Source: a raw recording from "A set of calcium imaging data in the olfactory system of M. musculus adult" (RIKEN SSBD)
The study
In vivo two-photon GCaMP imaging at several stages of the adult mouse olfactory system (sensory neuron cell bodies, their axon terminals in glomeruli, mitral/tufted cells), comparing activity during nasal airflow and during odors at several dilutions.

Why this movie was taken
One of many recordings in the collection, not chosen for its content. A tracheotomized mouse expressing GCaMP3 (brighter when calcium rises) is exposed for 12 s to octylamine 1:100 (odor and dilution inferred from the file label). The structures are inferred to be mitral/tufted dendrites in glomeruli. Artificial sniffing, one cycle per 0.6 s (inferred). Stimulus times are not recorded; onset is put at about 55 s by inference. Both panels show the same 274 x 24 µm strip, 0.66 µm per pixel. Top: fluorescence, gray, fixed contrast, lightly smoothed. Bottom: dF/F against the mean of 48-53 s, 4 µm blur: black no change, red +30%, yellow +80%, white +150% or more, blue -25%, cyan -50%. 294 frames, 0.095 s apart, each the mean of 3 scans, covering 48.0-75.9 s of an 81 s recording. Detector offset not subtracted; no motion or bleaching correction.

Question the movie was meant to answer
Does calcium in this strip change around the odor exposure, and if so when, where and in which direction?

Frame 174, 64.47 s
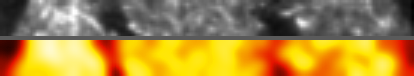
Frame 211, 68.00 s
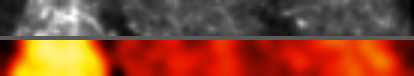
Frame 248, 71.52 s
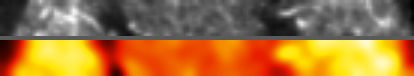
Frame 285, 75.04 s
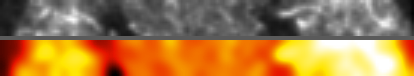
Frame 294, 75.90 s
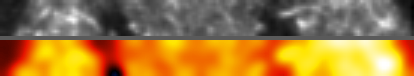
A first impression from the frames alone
Sniff-locked pulses return after the drop with new delays, although the left glomerulus keeps its step. From the notes' frame-by-frame traces: middle crests trail the left by about 0.1 s before the drop and 0.25 s after it, and right crests by 0.22 s then 0.31 s, in all four recordings. The sheets are too sparse to measure phase. Lower odor concentration can delay firing, but usually by much less. Inference: odor may have changed its route. During exposure each inhalation brings octylamine in; afterwards clean air may dilute odor on inhalation while odor leaving the mucosa re-stimulates receptors between inhalations, glomerulus by glomerulus. Altered feedforward inhibition is an alternative.

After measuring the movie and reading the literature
Two of three glomeruli pulse later after odor
In all four recordings of one strip of mouse olfactory bulb, the sniff-by-sniff calcium pulses of two smell-processing units jump about 0.15 and 0.11 s later when their signal falls, about when the odor should end, while a third unit keeps its rhythm to within about 0.02 s; the cause is untested.

The decisive tests could not be run: there is no record of airflow, of odor in the nose or of sensory terminals, and no second odor or animal. What follows establishes timing, not cause.

Each glomerulus in this strip pulses with the artificial sniff. Late in the exposure the middle one crests about 0.10 s and the right about 0.21 s after the left; after the shared drop the lags are about 0.25 and 0.32 s. On a fixed 0.6 s clock the middle shifts by 0.155 ± 0.006 s, the right by 0.111 ± 0.005 s and the left by 0.001 ± 0.002 s, in four of four trials. Every tile of the middle and right glomeruli shifts (120 of 120, 96 of 96 tile-trials) and none of the left (0 of 72). Scanned over time, the largest change falls at 66.6-68.1 s in all four.

The recording's form does not explain it. The strip, the three-scan averaging and the excerpt are the same for all three glomeruli. Gray scaling and deconvolution leave the shift unchanged, and a simulated non-linear indicator with frame averaging moves phase by at most 0.014 s. Phase steps at glomerular borders, against spillover; motion is about a pixel.

Several measurements narrow the claim. The middle glomerulus already lagged by 0.16-0.28 s early in exposure, when its pulses were weak, and shortened to 0.10 s. Late timing is therefore not unique to the period after odor, and partly follows drive. Matched for amplitude and level, pairs existed in only four of eight cases and the shift was smaller, 0.094-0.115 s. The left glomerulus wanders by up to 0.02 s and is irregular for a cycle or two at the drop. Lags creep up slightly afterwards.

Pulse size alone is still insufficient: the right glomerulus is larger afterwards yet later, and the middle one's lag does not shorten as its pulses grow again. Nor is it a return to clean-air timing, when the middle crested with the left. I favour loss of an early, inhalation-timed drive, leaving a later one (45%); changed inhibition (25%) and the first reader's altered route (20%) remain. A simple route reversal fits poorly, because it predicts half-cycle shifts everywhere.

Nearest known is PMC13066794, which describes persistent post-odor states in mouse mitral/tufted glomeruli; phase advance with excitation is known too (PMC7378796). What remains new is the abrupt, selective jump in sniff timing around odor end. Iwata 2017, the probable source, and Patterson 2013 were not readable and may contain it.

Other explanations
1. Altered feedforward or lateral inhibition (about 25%), untested. For: neighbours shift by different amounts; M is suppressed at onset and R is low in mid-exposure and high afterwards. Mitral cells are reported to advance in phase when excited. Against: nothing measured directly.
2. Changed odor route, re-stimulation between inhalations (first reader; about 20%), untested. Against: L stays, and M and R move a quarter and a fifth of a cycle, not a half; M already had a similar lag early in the odor, when the route should be normal. A glomerulus-specific version is not excluded.
3. Sniff timing or waveform changed (about 6%). Against: L within 0.02 s in every stable window. L shows brief deviations and a missed or small pulse at the drop, so a momentary disturbance of flow is possible; it would not explain a lasting shift of M and R alone.
4. Indicator, averaging, display or excerpt (about 2%). Simulated GCaMP-like non-linearity with separate rise and decay and a 95 ms average moves phase by at most 0.014 s over 16 baseline/amplitude combinations. Deconvolution, differentiation, log and gamma leave the shift at 0.149-0.163 (M) and 0.105-0.116 s (R).
5. Spillover or motion (about 2%). Phase is flat within glomeruli and steps at borders; apparent motion 1.2 px or less.
6. Return to the clean-air phase: rejected for M in 4 of 4 (clean-air lag 0.00-0.02 s); not testable for R.

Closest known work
Nearest: PMC13066794 (opened, passages). Mouse mitral/tufted glomeruli have distinct, persistent post-odor responses, anticorrelated with odor responses. Same: lasting post-odor state in tufts. Left as new: timing within the sniff, a glomerulus-specific jump around odor end beside an unshifted neighbour.
PMC7378796 (opened, passages): sniff-locking; says mitral cells phase-advance with odor excitation, tufted cells change rate. Same: phase depends on odor drive, and M's shortening lag during exposure is this kind of effect. Differs: no offset jump in passages read.
PMC4672005 (opened, passages): latency varies with concentration and adaptation; within odor, not after it.
PMC6397952 (opened, passages): responses to concentration decrements by spike count, not timing.
PMC8059884, PMC6597857, PMC12236928, PMC3432043 (opened, passages): diverse inhalation-linked timing; no offset jump in passages read.
PMC3761593 (Patterson 2013, odor afterimage): tried, not available.
PMC3626767, PMC4208450 (retronasal input): abstracts only.

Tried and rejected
Rejected: lasting pump slip, indicator kinetics and non-linearity, display scaling, frame averaging, spillover, motion, gradual drift across the drop, return of M to its clean-air phase. Saturation is slight (about 0.05% of pixels at 254 or above). Withdrawn from my first draft: that L keeps 'exactly' its rhythm (it wanders by up to 0.02 s, more for a cycle or two at the drop), and that M's late phase belongs only to the period after odor (it lags 0.16-0.28 s early in exposure). Incomplete: amplitude- and level-matching, possible in 4 of 8 cases.

